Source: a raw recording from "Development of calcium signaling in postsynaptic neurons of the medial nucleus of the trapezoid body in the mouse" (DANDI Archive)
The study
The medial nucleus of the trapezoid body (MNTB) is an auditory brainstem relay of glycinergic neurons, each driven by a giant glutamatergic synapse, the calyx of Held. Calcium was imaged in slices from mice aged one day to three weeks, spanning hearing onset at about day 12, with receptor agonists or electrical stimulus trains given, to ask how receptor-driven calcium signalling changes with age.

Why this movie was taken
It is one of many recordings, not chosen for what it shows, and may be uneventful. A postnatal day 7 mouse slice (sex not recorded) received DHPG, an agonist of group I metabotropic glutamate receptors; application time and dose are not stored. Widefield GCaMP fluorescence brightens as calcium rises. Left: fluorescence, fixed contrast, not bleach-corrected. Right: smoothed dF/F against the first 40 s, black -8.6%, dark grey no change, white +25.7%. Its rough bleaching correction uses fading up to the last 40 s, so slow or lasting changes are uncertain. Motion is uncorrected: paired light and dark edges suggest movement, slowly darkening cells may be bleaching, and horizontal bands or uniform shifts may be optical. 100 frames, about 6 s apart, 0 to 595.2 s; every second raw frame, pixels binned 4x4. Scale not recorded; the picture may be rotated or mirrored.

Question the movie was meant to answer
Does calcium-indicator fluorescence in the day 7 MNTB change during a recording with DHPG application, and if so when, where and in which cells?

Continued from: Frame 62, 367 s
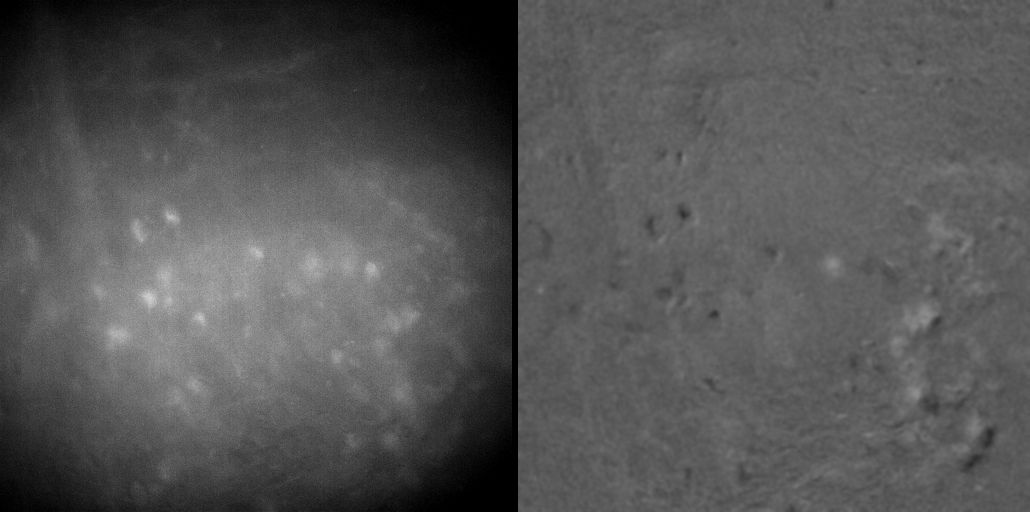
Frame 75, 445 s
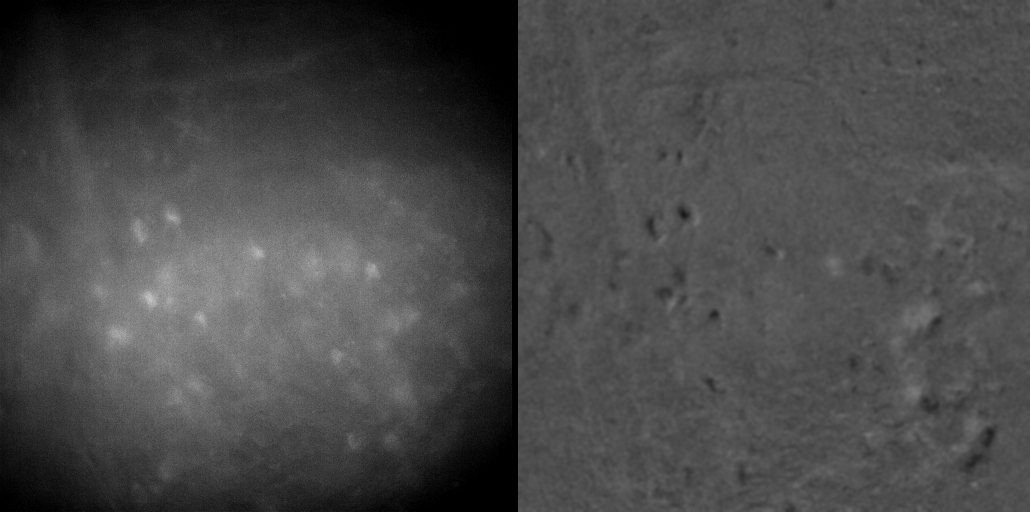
The isolated soma, the best candidate for a DHPG response, now loses part of its signal. Its contrast against the surrounding neuropil weakens gradually, visibly by 391 to 409 s, and by 445 s it has lost over a third but is not gone, so the plateau no longer holds. If this was receptor-driven calcium, the neuron may be pumping calcium out and refilling its stores as mGluR1 or mGluR5 signalling desensitizes or DHPG washes out.

The bright somata lose only about a tenth of their contrast over the same time, so shared bleaching or blur accounts for only part of the fall. The far-edge patches soften too, although the tissue there keeps its new position, so sideways movement does not explain their fading. However, the central neuron's light partner sharpens and some drift resumes on the opposite side of the nucleus, so a local change of focus remains possible and the fall does not establish calcium recovery.

No new neuron brightens. Bands at about 403 to 409 and 421 to 427 s collapse by 439 s, and the remaining added light fades slowly to about 2%, in tissue beyond the nucleus as well; both are probably optical.

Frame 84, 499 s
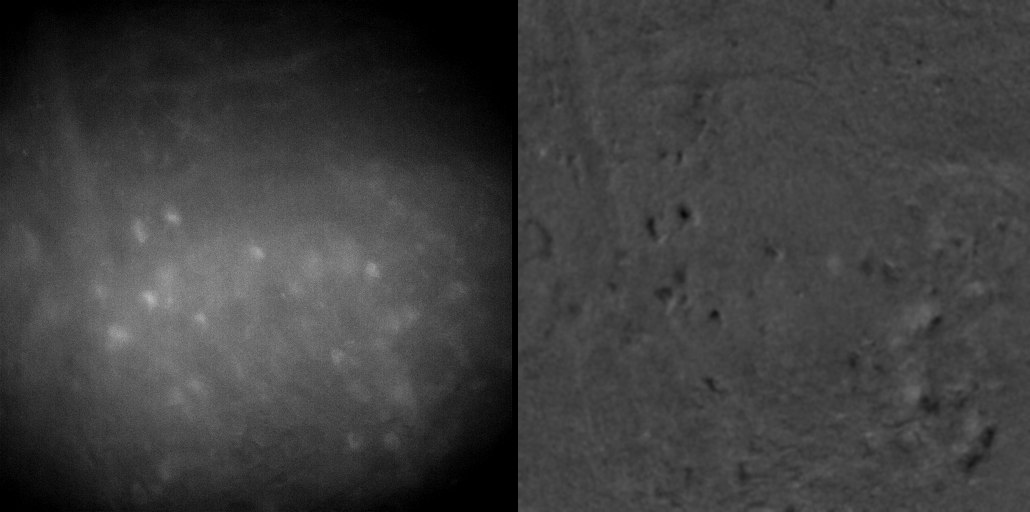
The isolated soma keeps losing signal. Its contrast against the neuropil falls slowly from 445 s and is only faint at 499 s, a little under half of its peak, so the decline that began around 391 to 409 s has continued for about 100 s. If DHPG raised calcium here, the neuron is probably still pumping it out and refilling its stores as mGluR1 or mGluR5 signalling wanes. The bright somata, including the central neuron and dark pair, keep nearly the same dark spots and light partners. Fresh sideways movement therefore explains this part of the decline less well than it did by 445 s. A slow return of focus or bleaching remains possible, especially as the far-edge patches soften too while keeping their dark borders.

No new neuron brightens. Bands at 463 s and from 475 to 487 s lift tissue on both sides of the cell-rich middle and are gone by 493 s, and the whole field is back to its baseline level by 499 s, so these shifts are probably optical.

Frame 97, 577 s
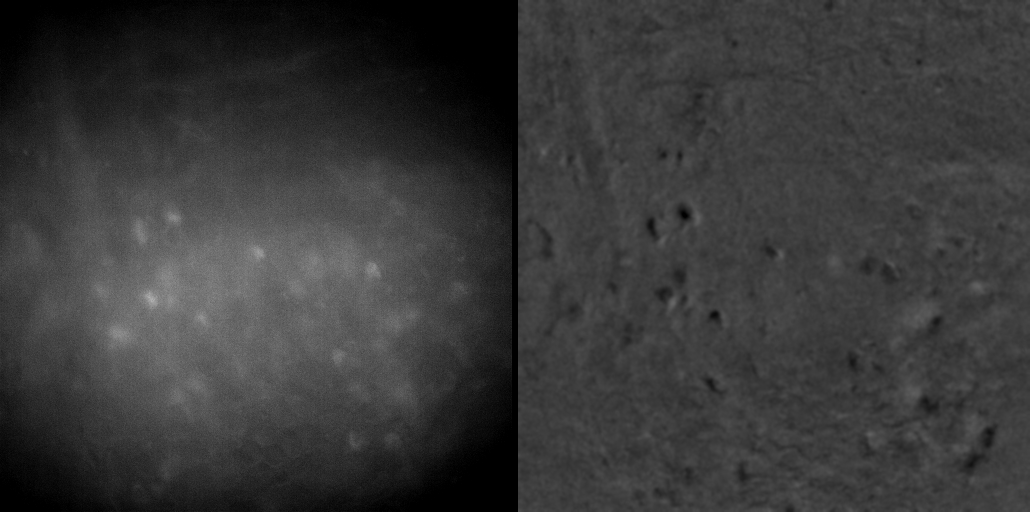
The fall in the isolated soma has nearly stopped. From 499 s to about 565 s its contrast holds at a little under half of its peak, and by 577 s it slips slightly further; the pale patch is faint but still present, with no rebound or oscillation. If DHPG had raised its calcium, the neuron would have extruded much of the excess as mGluR1 or mGluR5 signalling waned, yet it has not returned fully to rest within the recording. A small lasting calcium elevation or an incomplete return of focus could leave this residue. The far-edge patches also soften slightly but remain, with their dark borders fixed.

The bright somata, including the central neuron and dark pair, keep their dark spots and light partners, and those on the opposite side of the nucleus are still creeping further from their starting position. No new neuron brightens. The field stays within about 1% of baseline, which says little about calcium because the bleaching correction is set by these last frames and forces the field back toward zero.

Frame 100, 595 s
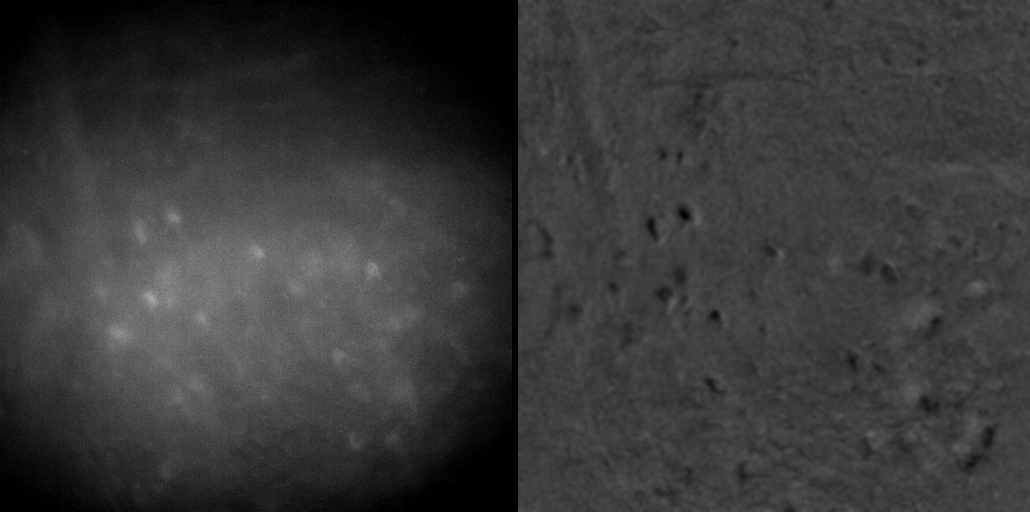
The MNTB neurons end the recording with no new calcium change between 577 and 595 s. The isolated soma still stands slightly above its neuropil, at about a third of its peak, without rebound, while the far-edge patches, their dark borders and the dark spots of the bright somata hold their places.

Over the whole movie, then, that soma is the most plausible DHPG responder: it rose from about 162 s, gained most of its signal by 240 s, held it until about 380 s and then lost roughly two thirds. Such a course would suit mGluR1 or mGluR5 recruiting store release and calcium entry, then desensitizing or losing agonist. A few far-edge cells brightened and partly faded alongside it; their tissue moved but did not move back as they faded, so they are weaker candidates. The field-wide added light, from 132 s to about 370 s with a slow tail, began before these cells rose and thinned before they faded. If it came from the perfused solution it would bracket the application, but that is a guess, and a focus change could still mimic the rise. The remaining somata show no convincing rise, but displacement and bleaching could hide small responses, so this does not show that day 7 MNTB neurons lack functional group I receptors.

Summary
Day 7 MNTB principal neurons receive glutamate from young calyces of Held. DHPG bypasses the synapse and activates mGluR1 and mGluR5, which in other neurons release stored calcium through Gq and IP3 and may open entry channels. Here, most bright somata never rose convincingly. From about 54 s their paired dark and light edges showed displacement, and bleaching may have darkened them further. One isolated, initially dim soma brightened from about 162 s, gained most of its signal by 240 s, held it until about 380 s and then faded, keeping about a third of its peak at 595 s. Several far-edge patches rose alongside it, mainly from 174 s, and later softened, but their tissue also slid slightly inward. The largest change was not cellular: the whole field gained light from 132 s, stayed about 17% up from 200 to 319 s, and fell to about 4% by 367 s, with a slow tail. Dim and bright tissue gained similar amounts, and the bright somata did not stand further above their surroundings, so this was an added veil of light rather than stronger excitation or calcium in these cells. A fluorescent solution or stray light is likely. Brief bands that came and went throughout are also optical; they appear in a GABA and glycine recording too.

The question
Partly. GCaMP fluorescence does change, but the movie does not establish that DHPG caused it. The best candidate is the isolated far-side soma: absent from the dF/F map at 0 and 144 s, clear at 265 and 367 s, and faint but present at 595 s. It about doubled its brightness above its surroundings without narrowing, while neighbouring bright cells did not brighten, which favours calcium over refocusing without excluding it. The far-edge patches at 265 and 367 s are possible additional responders, confounded by movement. The other bright somata show no convincing response, though displacement and bleaching could hide small ones. The application time is not stored. The veil may mark the solution: similar rises occur twice in another day 7 DHPG run that included blockers, and none in the GABA and glycine recording, but not every DHPG recording shows one. Cell types remain unconfirmed.

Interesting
First, the candidates were dim at rest, while the brightest somata did not respond. In slices of newborn mouse cortex, neurons overfilled with calcium-bound GCaMP lie mainly near the cut surface, accompany dying cells and ignore stimuli (PMC11232372), so the bright cells here may be damaged. Low to moderate confidence; test with a viability dye and a final ionomycin calibration.

Second, the isolated soma began to rise about 30 s after the veil appeared and began to fade shortly after the veil had thinned. If the veil is the drug solution, this is the order expected of a response that follows DHPG into and out of the slice. Low confidence; test by logging application times and imaging the solution alone, with mGluR1 and mGluR5 antagonists on repeated doses.

Third, the soma held a plateau for more than two minutes without obvious oscillation. In cultured cortical neurons the lasting phase of a DHPG response depends on store-operated entry (PMC5735122), and the same could apply here. Moderate confidence in the local brightness time course, low in the mechanism; test by removing external calcium or blocking store-operated channels, with a calcium-insensitive red marker to reveal focus changes.

